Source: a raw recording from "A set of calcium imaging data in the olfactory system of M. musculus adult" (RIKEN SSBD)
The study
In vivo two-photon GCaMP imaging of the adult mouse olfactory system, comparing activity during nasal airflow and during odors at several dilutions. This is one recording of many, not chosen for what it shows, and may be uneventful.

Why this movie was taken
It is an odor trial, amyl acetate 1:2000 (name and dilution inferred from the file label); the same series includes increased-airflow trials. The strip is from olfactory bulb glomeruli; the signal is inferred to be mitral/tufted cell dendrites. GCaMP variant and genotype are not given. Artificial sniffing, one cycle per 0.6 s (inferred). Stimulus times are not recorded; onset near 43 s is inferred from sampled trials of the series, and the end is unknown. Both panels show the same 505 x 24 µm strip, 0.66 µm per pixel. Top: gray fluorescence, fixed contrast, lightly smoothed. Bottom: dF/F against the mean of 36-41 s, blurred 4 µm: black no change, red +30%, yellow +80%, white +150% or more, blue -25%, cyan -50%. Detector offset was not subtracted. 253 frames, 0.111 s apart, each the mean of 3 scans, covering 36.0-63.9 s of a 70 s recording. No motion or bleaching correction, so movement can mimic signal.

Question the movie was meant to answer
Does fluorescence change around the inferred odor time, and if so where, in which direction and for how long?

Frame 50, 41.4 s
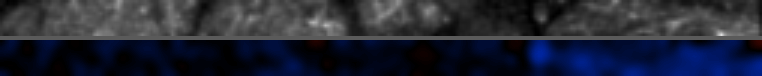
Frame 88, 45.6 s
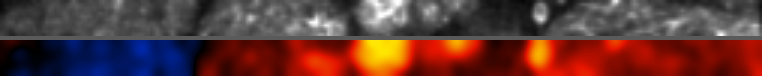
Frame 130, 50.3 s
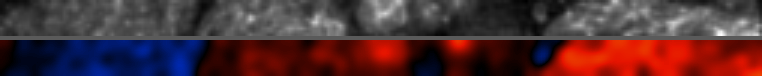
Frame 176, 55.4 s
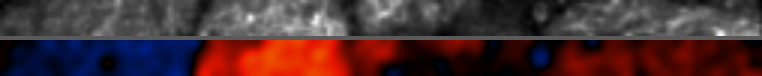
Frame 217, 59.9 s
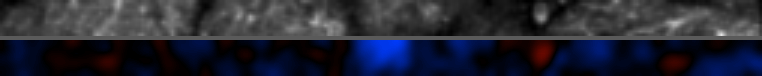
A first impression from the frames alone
Odor and increased airflow push the same two glomeruli in opposite directions. Seen here: odor lowers the first glomerulus and raises the last, and both return near baseline after offset. From the notes on another trial of this tissue, not these frames: increased airflow raises the first and lowers the last. Inference: the two may carry opposed airflow-dominated and odor-dominated signals, through mutual inhibition or because odorant reduces mechanical drive in some sensory neurons. It also makes an accidental flow increase an unlikely cause, though a flow decrease at the odor valve could mimic part of the pattern.

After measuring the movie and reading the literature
Odor and faster airflow swap two glomeruli's responses
In one strip of a mouse's smell centre, an odor quietened one cluster of nerve endings and excited another while stronger plain airflow did the reverse, but only these two of the seven regions measured clearly swapped, and each stimulus was seen only once.

What cannot be tested comes first: there is one odor trial, one airflow trial, no blank-valve trial, no flow trace and no sensory-axon imaging. The effect can be described but its cause cannot be settled.

The two trials show the same tissue (r=0.985, 0.3 px offset). During the presumed amyl acetate the first glomerulus falls by about 9% and the last rises by 40%, settling at about 22%. During increased airflow the first rises by 23%, settling near 9%, and the last falls by 6 to 11%. For both, 19 of 19 sniffs in each trial lie outside the range of 11 pre-stimulus sniffs, and 97% of pixels carry the reversal. Drift of the measured size would change either by 0.3% or less; axial movement was not measured directly. Averaging three scans and leaving the detector offset in cannot invert a sign.

The reversal is not general. Two of seven regions reverse, three rise to both stimuli, and two are mixed. Two separately tuned glomeruli would look the same as a true opposed pair.

The changes are partly changes in sniff-locked activity. In the first glomerulus the 0.6 s oscillation drops from 7.3 to 1.6 under odor and rises from 10.1 to 14.7 under airflow; in the last it doubles under odor and halves under airflow. A flow increase during odor is therefore not the sole cause, as the first reader argued.

A flow decrease is a live rival. It would lower the first glomerulus, and the airflow-excited sliver beside it also falls below baseline in 8 of 19 odor sniffs. Three other airflow-excited regions rise, but odor drive could hide a flow effect there.

Direct mutual inhibition gets no support. Spontaneous anticorrelation vanishes once slow drift is removed, and within the odor the slow courses run together. The odor dip starts within a sniff of the first rises elsewhere, while the airflow dip deepens slowly, so the two suppressions may differ.

The likeliest account, about 55%, is that the first glomerulus is airflow-driven and odor-suppressed, and the last odor-driven and suppressed during airflow. The site of suppression is unknown.

The nearest paper opened, PMC11908152, reports coexisting odor excitation and suppression in mitral/tufted glomeruli. What remains is the sign swap in this one pair of trials. The probable source (Iwata et al. 2017) could not be read, and filenames suggest that these trials underlie its Figure 4. It is scored as a modest new case of a known kind.

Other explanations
1) Flow DECREASE at the odor valve plus ordinary odor excitation (about 25%). FOR: predicts G1 down with lost sniff modulation, G6 up, and G0's late fall. AGAINST: airflow-excited G2-G4 rise, and G6's odor rise (+22 to +40%) exceeds its -11% airflow change; but odor drive could mask a flow effect in all of these. The deciding blank trial cannot be run.
2) Direct mutual inhibition of G1 and G6 (about 8%). AGAINST: detrended spontaneous sniff means show no anticorrelation (r=-0.03, 42 cycles in 4 segments, a weak test); within the odor their slow courses correlate positively (0.66); their edges are about 260 um apart, which does not itself exclude it.
3) Odorant reduces basal or mechanical drive in G1's sensory neurons: one version of the best account, about 30% for G1. FOR: G1's sniff modulation drops 4.5-fold. Needs sensory-neuron imaging. Does not explain G6's airflow suppression.
4) Accidental flow INCREASE during odor as sole cause: contradicted by both signs.
5) Artefact (about 3%). Lateral motion of the measured size gives 0.3% or less. Leakage does not set G1's sign. Bleaching does not give opposite reversible steps. Axial movement was not measured directly; image structure correlates at 0.92 or more with baseline. G1's measured x-shift has opposite signs in the two trials (+0.3, -0.3 px), but in the odor trial it persists after the signal recovers.
6) Trial-to-trial variation: not excluded, one trial per condition.

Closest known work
NEAREST OPENED: PMC11908152 (in part): awake mouse mitral/tufted glomeruli, odor excitation and suppression coexist and scale together. Same: some glomeruli fall while others rise. Differs: no airflow condition in the passages read. Left as new: the same two glomeruli reversing sign between odor and increased airflow, in one pair of trials.
PMC3027679 (in part): rat spikes, odor crossed with nasal flow rate; cells whose odor response changed with flow were not systematically those whose spontaneous activity did. Same: separates airflow and odor effects per cell. Differs: no sign reversal in the passages read.
PMC13116878 (in part): glomerulus-specific basal activity partly driven by airflow. Differs: no odor/airflow sign comparison in the passages read.
PMC7335155 (in part): odor antagonism and inhibitory responses in sensory neurons and glomeruli. Differs: mixtures, not airflow.
PMC7378796 (in part): sniff-locking; cites work in which faster sniffs depolarize tufted and hyperpolarize mitral cells.
PMC3398873 and PMC3610170: opened in part, no match in the passages read.
Not read: Oka 2009 (PMC6666155, not open), Inagaki 2020 and Iwata 2017.

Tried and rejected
Mutual inhibition from spontaneous anticorrelation of G1 and G6: r=-0.51 (p=0.001) before detrending, gone after (r=-0.03, p=0.43). The same test gives G1-G4 r about 0.4 (uncorrected p 0.01-0.05), so it can detect a coupling.
Motion: sub-pixel drift (the first script failed), with a simulated effect of 0.3% or less.
Halo from neighbors: the G1/G2 septum follows G1's sign in both trials (-14%, +15%) although G2 rises.
Sniff timing reversal: G1 and G6 phases move by about 40 degrees or less, so the main change is in amplitude and mean.
Opposition as a rule of the field: rejected, 3 of 7 regions rise to both.
Projection and excerpting: each frame averages 3 scans (0.111 s, about 5 per sniff), too fine to invert a 12 s mean. The detector offset shrinks dF/F but cannot change its sign. The strip is 24 um tall, one plane and 28 s of 70 s, so whole-glomerulus and later behavior is unseen.

